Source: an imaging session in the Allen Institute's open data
# Inhibition in visual cortex keeps reporting change after the mouse quits

For 44 minutes a mouse watched flashing photographs and licked for water when the picture changed. She caught 85% of the changes, though she also licked at nearly a fifth of unchanged pictures. Then, within about two minutes, she gave up, and she let all of the last 79 changes go by. The pictures kept coming, and 440 inhibitory neurons in her primary visual cortex were recorded throughout.

Her quitting pulled apart two signals that normally arrive together. One was a fast burst, shared by nearly all the interneurons, that roughly tripled when the picture changed. It carried on almost unaltered. The other was a later wave, strongest in deep cells, that accompanied the act of responding. It left with the behaviour. A third signal showed when the pictures stopped: the cells that seemed to notice one missing flash stayed active through five minutes of blank screen.

## The cells and the experiment

Cortical inhibition comes from several families of cells. Parvalbumin (PV) cells pool local excitation and inhibit the cell bodies of pyramidal neurons. Somatostatin (SST) cells inhibit dendrites. VIP cells mainly inhibit other interneurons, and neurogliaform cells spread slow inhibition from layer 1. In this mouse, a female nearly four months old, the calcium indicator jGCaMP8s was targeted to all of them at once. The recording therefore shows how inhibition as a whole divides its work, but any family name given to a cell below is a guess.

The cells lay in a column 400 µm wide, at eight depths from 40 to 320 µm, which is roughly layer 1 to the top of layer 4. Each was sampled about 11 times a second. The tissue crept during the session, so cells near the edges are left out, as are 13 that may have appeared at two depths. Activity is given as ΔF/F, the percentage rise in a cell's fluorescence over its resting level. A "response" is the rise from just before a flash to 100–350 ms after its onset.

One of eight photographs appeared for 250 ms every 750 ms, with grey in between, and repeated until another replaced it. About 4% of flashes were skipped. By the protocol, this was the trained mouse's first day with these eight pictures. Five minutes of grey screen came before and after the hour-long task, and a short film, shown ten times, ended the session.

## 1. Almost every interneuron answers, in a repeatable order

Repeated flashes excited 415 of the 440 cells (94%) and suppressed 12. More than half, 245 cells, were excited by all eight pictures. With the glow from the surrounding mesh of axons and dendrites subtracted in full, 84% were still excited, though only about a third by all eight. Only two cells showed no response to any picture, and only one of those also ignored the film. Silent cells are hard to find by imaging, so they may be undercounted.

Broad tuning did not erase the picture's identity. Response patterns from the working period identified the picture on 95% of the changes that came after the mouse quit, against about 13% by chance.

After a change, the typical cell reached half its peak in 113 ms. The central 80% of cells spanned 78 to 165 ms, and they largely kept their places in that order (rank correlation 0.85 between separate halves of the trials). The order did not follow the layers, since the median at every depth lay between 105 and 123 ms. Early and late cells are thus intermingled. They probably differ in their inputs, although differences in calcium handling would also spread these times.

## 2. One flash adapts the circuit, mainly to that picture

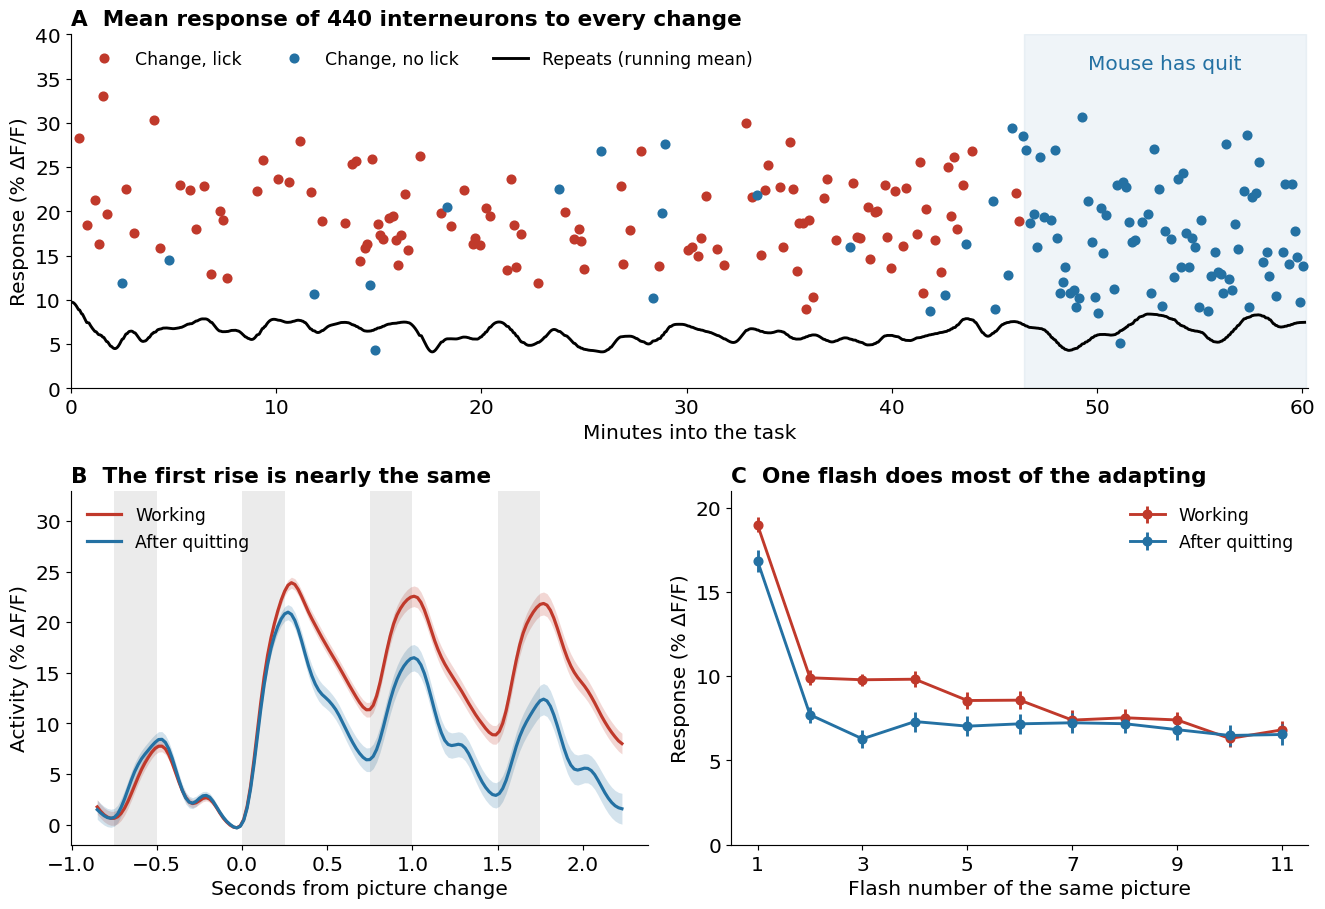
*Population responses across the hour (A), around a change (B) and over repeats (C). In all figures, narrow grey bars mark flashes, and bands and error bars are standard errors.*

A changed picture evoked a mean response of 18.3% ΔF/F, against 6.3% for a picture already shown at least four times running. The boost was reliable in 406 cells (92%). Most of it was gone by the second flash. After the mouse quit, the second response was already within 17% of its final level. While she worked it was 59% above that level and took about six seconds more to settle. What looks like slow adaptation in a working animal may therefore be largely the fading aftermath of moving and drinking.

The interneurons were not simply tiring. The 245 cells excited by every picture gave 11.7% to repeats of their best picture and 5.9% to repeats of their worst. Yet a change to the worst picture gave 16.7%. A fatigued cell would answer weakly to everything. These cells more likely pool many picture-selective inputs, each of which weakens with use, so that any new picture arrives through fresh ones. Depressing synapses have been proposed as the memory behind this task (Hu et al., 2021, PLoS Computational Biology).

Little adapted over the hour. The change response showed no trend across the 44 working minutes (rank correlation −0.04). The very first change to each unseen picture evoked 16–33% more than later ones, depending on how fluorescence is measured, and the excess was gone by that picture's second turn. This hint of a novelty signal rests on seven events and was not significant on every measure.

## 3. The change signal outlasts the mouse's interest

The change response was 19.0% while the mouse worked and 16.8% after she quit, a real but small loss. Its earliest part, 80–200 ms after onset, did not reliably differ (14.3% and 13.4%). Responses to repeats stayed put, at 6.2% and 6.6%. Movement was not needed: with no licking and the running wheel still, changes evoked 16.3% and repeats 5.8%.

Single flashes remained informative. After she quit, the pattern across cells ranked a change above a repeat 97% of the time. Her hit rate fell from 85% to zero while this part of cortex went on registering nearly every change.

The comparison between the present picture and the last one thus seems to run automatically, as adapting inputs would. Whatever ended her performance, perhaps satiety after 116 rewards, probably acted on the circuits that use the signal. Quitting happened only once, so its effects cannot be fully separated from those of elapsed time.

## 4. Deep interneurons add a wave tied to action

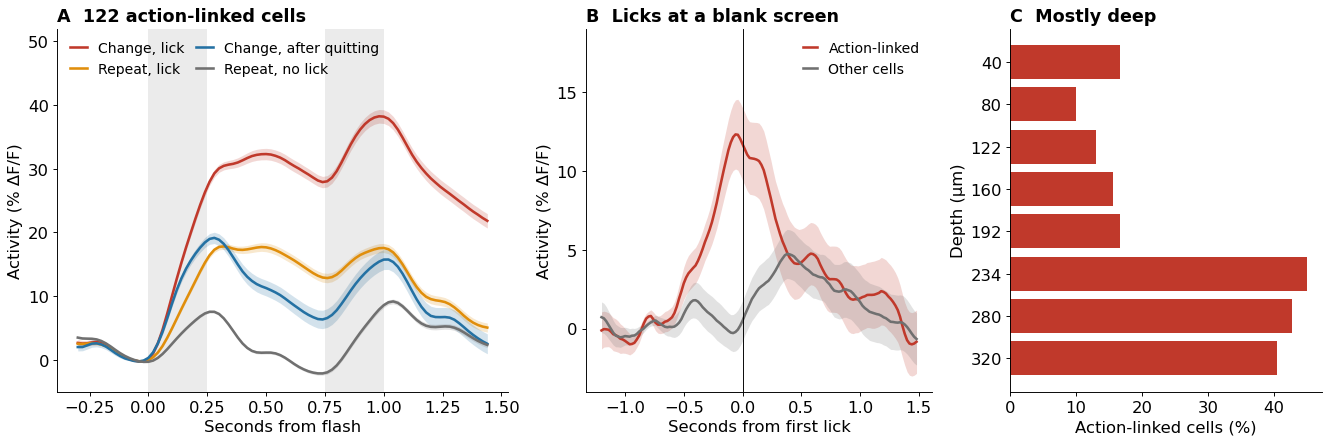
*Cells that are strongly active when the mouse licks by mistake (A), the same cells during licks with no picture present (B), and their depths (C).*

The mouse often licked at an unchanged picture, which earned nothing and postponed the next change. About half a second after such flashes, 304 cells were more active than after repeats she ignored, and 122 of them exceeded the ignored-repeat level by more than 10% ΔF/F. These 122 action-linked cells were unevenly placed. They made up 14% of the cells down to 192 µm and 43% of those from 234 µm downward, with an abrupt step in between.

Although picked out by mistakes, they accounted for the late difference between working and quitting. At 450–700 ms after a change they stood at 31% when she licked and at 9% once she had quit. The other 318 cells averaged 10% in both cases.

The wave needed neither a picture nor water. Before the task began, the mouse made 30 bouts of licks at the blank screen. The action-linked cells rose by 11%, reaching half their peak about 270 ms before her tongue touched the spout. The wave was not just background glow, because 121 of the 122 cell bodies brightened more than their surroundings during mistaken licks.

It may not belong to the tongue alone. The wheel moved with nearly every mistaken lick, and began to move before the blank-screen licks. Wheel movements without licking raised the same cells by 15%, but less selectively, since the other cells rose about two-thirds as much. Fourteen bouts of spout contact late in the session, possibly grooming, did not raise the action-linked cells at all. Nor was the wave the familiar effect of running. Her rare runs after quitting lifted the population mean from 15% to 54%, but a cell's gain from running barely predicted its gain from licking (correlation 0.12).

The best description is a signal that accompanies the start of an action, most distinctly a move to lick. Axons from frontal cortex are known to carry lick-related activity into layer 1 of this area (Broom et al., 2022, Cell Reports), and such axons or a fast arousal input could supply it. PV cells, which are common in the deeper planes, are plausible recipients.

## 5. The size of the burst tracks the mouse's mistakes

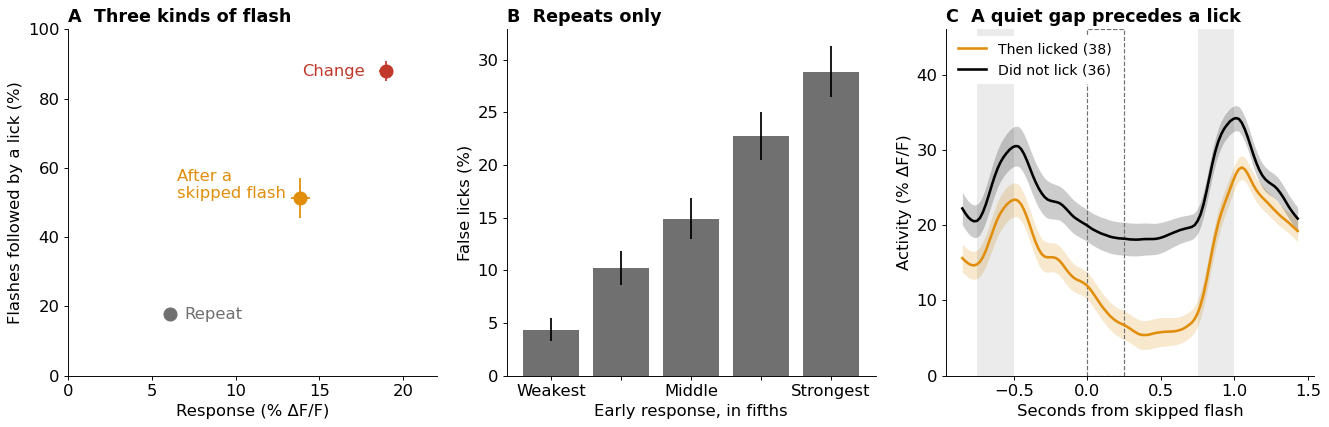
*Licking against population response while the mouse worked (A, B), and activity around a skipped flash (dashed box), split by whether she licked at the next one (C).*

A skipped flash lengthens the grey interval from 0.5 to 1.25 seconds. That pause restored about 60% of the response lost to adaptation, so the same old picture now evoked 13.6%. It still restored about half after she had stopped licking. The cells most boosted by a change were also those most boosted by the pause (correlation 0.74).

Her licking followed the same order. When she had not just been licking, she licked at 18% of ordinary repeats, 51% of flashes that followed a skip and 88% of changes, but during only 8% of the skips themselves. Changes came only after three lick-free seconds, and after such a wait the first two rates were higher, at 25% and 69%. Mice are known to lick at the flash after a skip, and the depressing-synapse model predicts it (Hu et al., 2021). Here the inhibitory population showed the intermediate response that the model calls for.

The link held among ordinary repeats too. Across 1,714 of them, the weakest fifth of early responses was followed by a false lick 4% of the time, and the strongest fifth 29% of the time. The relation survived allowance for the picture, wheel movement, elapsed time and recent licks and rewards. It held even for licks that came more than 550 ms after the flash. A chance surge in cortex may look like a change to the rest of the brain. But the action wave also starts well before the tongue arrives, so the surge could reflect a decision already under way. The 16 changes that drew no prompt lick while she worked evoked somewhat less than the rest (16% against 20%), but their earliest part did not reliably differ.

The state of the circuit during a skip also foretold her choice. When the interneurons were in the quieter half of their range at the end of the gap, she licked at the next flash on 28 of 37 occasions. When they were in the more active half, she licked on 10 of 37. This overstates the link, because quiet gaps and these licks were both commoner early in the task and when the wheel was still, and part of the difference in activity was present before the skip. A weaker relation remained after the same allowances, and there was little of it before ordinary repeats. One guess is that lingering inhibition blunts the returning picture. Another is that both reflect arousal. With only 74 trials, this is a lead to follow.

## 6. Cells that rise during a skipped flash lie in two tiers

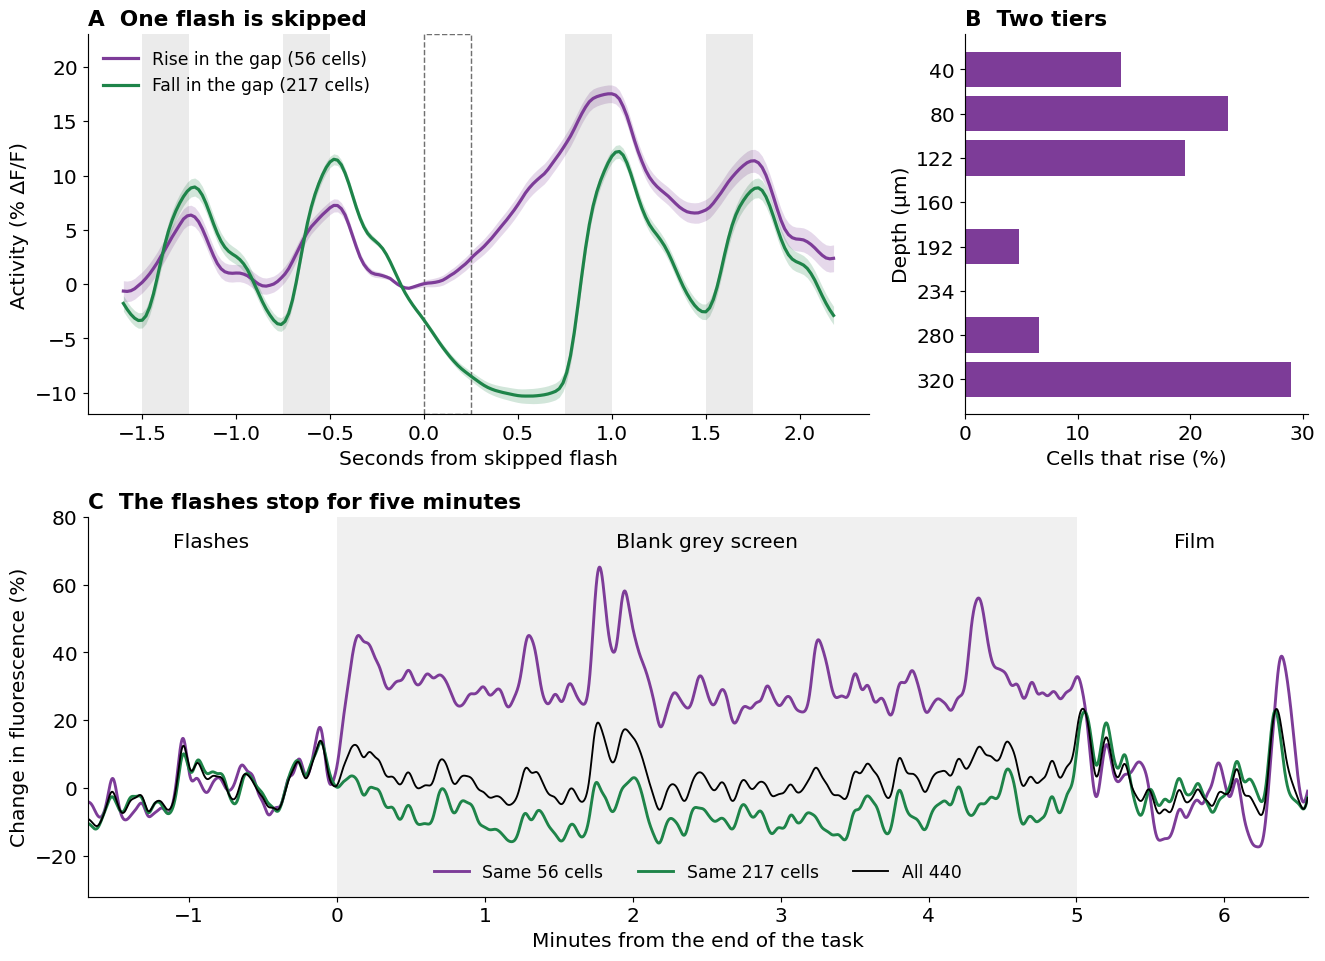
*Cells that rise or fall during a skipped flash (A), the depths of those that rise (B), and the same groups after the task ends (C). The tallest peaks in C accompany or follow wheel movement.*

When a flash failed to come, 217 cells (49%) sank further, as cells deprived of their input should. Another 56 (13%) climbed. They began 100–200 ms after the flash was due and rose steadily, gaining about 10% before the next picture arrived. The climb was the same size while the mouse worked, after she quit and when she sat still, so it did not depend on her seeking reward.

These cells made up 20% of the population at 40–122 µm and 29% at 320 µm. Between 160 and 234 µm there were only 2 among 138 cells. Both tiers appeared in separate halves of the trials. The upper tier is the more secure: 26 of its 28 cells rose reliably even before background glow was removed, against 9 of the 26 deep cells. The middle depths did hold cells that began to recover late in the gap, but they seldom climbed above their starting level.

VIP cells are known to ramp up during skipped flashes among familiar pictures, and to do so much less among new ones (Garrett et al., 2020, eLife). The upper tier answered repeated flashes weakly, with about 2% against 5% in neighbouring cells, and gained about twice as much as those neighbours when the mouse ran. These may be VIP cells that ramp even on the first day. The deep tier answered flashes as strongly as its neighbours, with about 8%, and had no such marked preference for running. It may be another type, which a study of VIP cells alone would miss.

## 7. The same cells stay on for minutes of blank screen

A rise during a skipped flash is often read as expectation or surprise. The end of the task tested that reading. When the flashes stopped for good, the 56 cells brightened by 31%. Four minutes later, long after a missing flash could have been surprising, they were still up by 30%. By then the mouse was fidgeting and touching the spout, but they were also about 25% up in the stretches when she sat still. On average they dropped back within seconds of the start of the film. Most of them, 44 of 56, had also been more active on the opening grey screen, before the day's first flash, than in the early minutes of the task.

This was one end of a population-wide exchange. With the mouse still, 114 cells were more active on the blank screen than during either flashes or film, and 100 were less active. Each group shifted by about 20% from its level during the flashes. Of the 56 rising cells, 37 belonged to the first group and none to the second. Across all cells, behaviour during one skipped flash predicted behaviour over minutes of grey (rank correlation 0.61). Over these longer times the two tiers merged, for nearly a quarter of the cells at the middle depths also preferred the blank screen.

The two shifts nearly cancelled. Mean fluorescence across all 440 cells was the same to within about 3% during the last flashes, the blank screen and the film. Taking the pictures away changed which interneurons were active far more than it changed the total. At the start of the session, the grey screen gave about 5% less than the first, more active, minutes of the task. Equal fluorescence also need not mean equal inhibition, since different families have different targets.

The simplest mechanism is release from suppression. Pictures would drive one set of interneurons, which holds down a second, tonically excited set. Most rising cells were themselves briefly excited by flashes, so the suppression would have to outlast that excitation. A skipped flash would then give a first glimpse of the state the circuit settles into with nothing to see. VIP and SST cells inhibit each other and prefer weak and strong contrast respectively (Millman et al., 2020, eLife), so they could form such a pair. An expectation signal may be present as well, but these cells do not need one to explain their rise.

## What this adds up to

In this one mouse, visual cortical inhibition carried three separable things: a fast, nearly universal measure of how fresh the picture was; a deeper wave when she acted; and a slow exchange between cells that favour pictures and cells that favour a blank screen. Of these, only the action wave depended much on her taking part. Her rare runs moved the population mean more than any of them.

All of these are correlations, from one session without excitatory cells or measurements of pupil size and brain movement, and without a familiar-picture day for comparison. Interneuron subtypes are known to differ systematically in how they follow brain state (Bugeon et al., 2022, Nature). The deep action-linked cells and the two tiers that rise during a skipped flash are the groups whose molecular identity would be most worth learning.

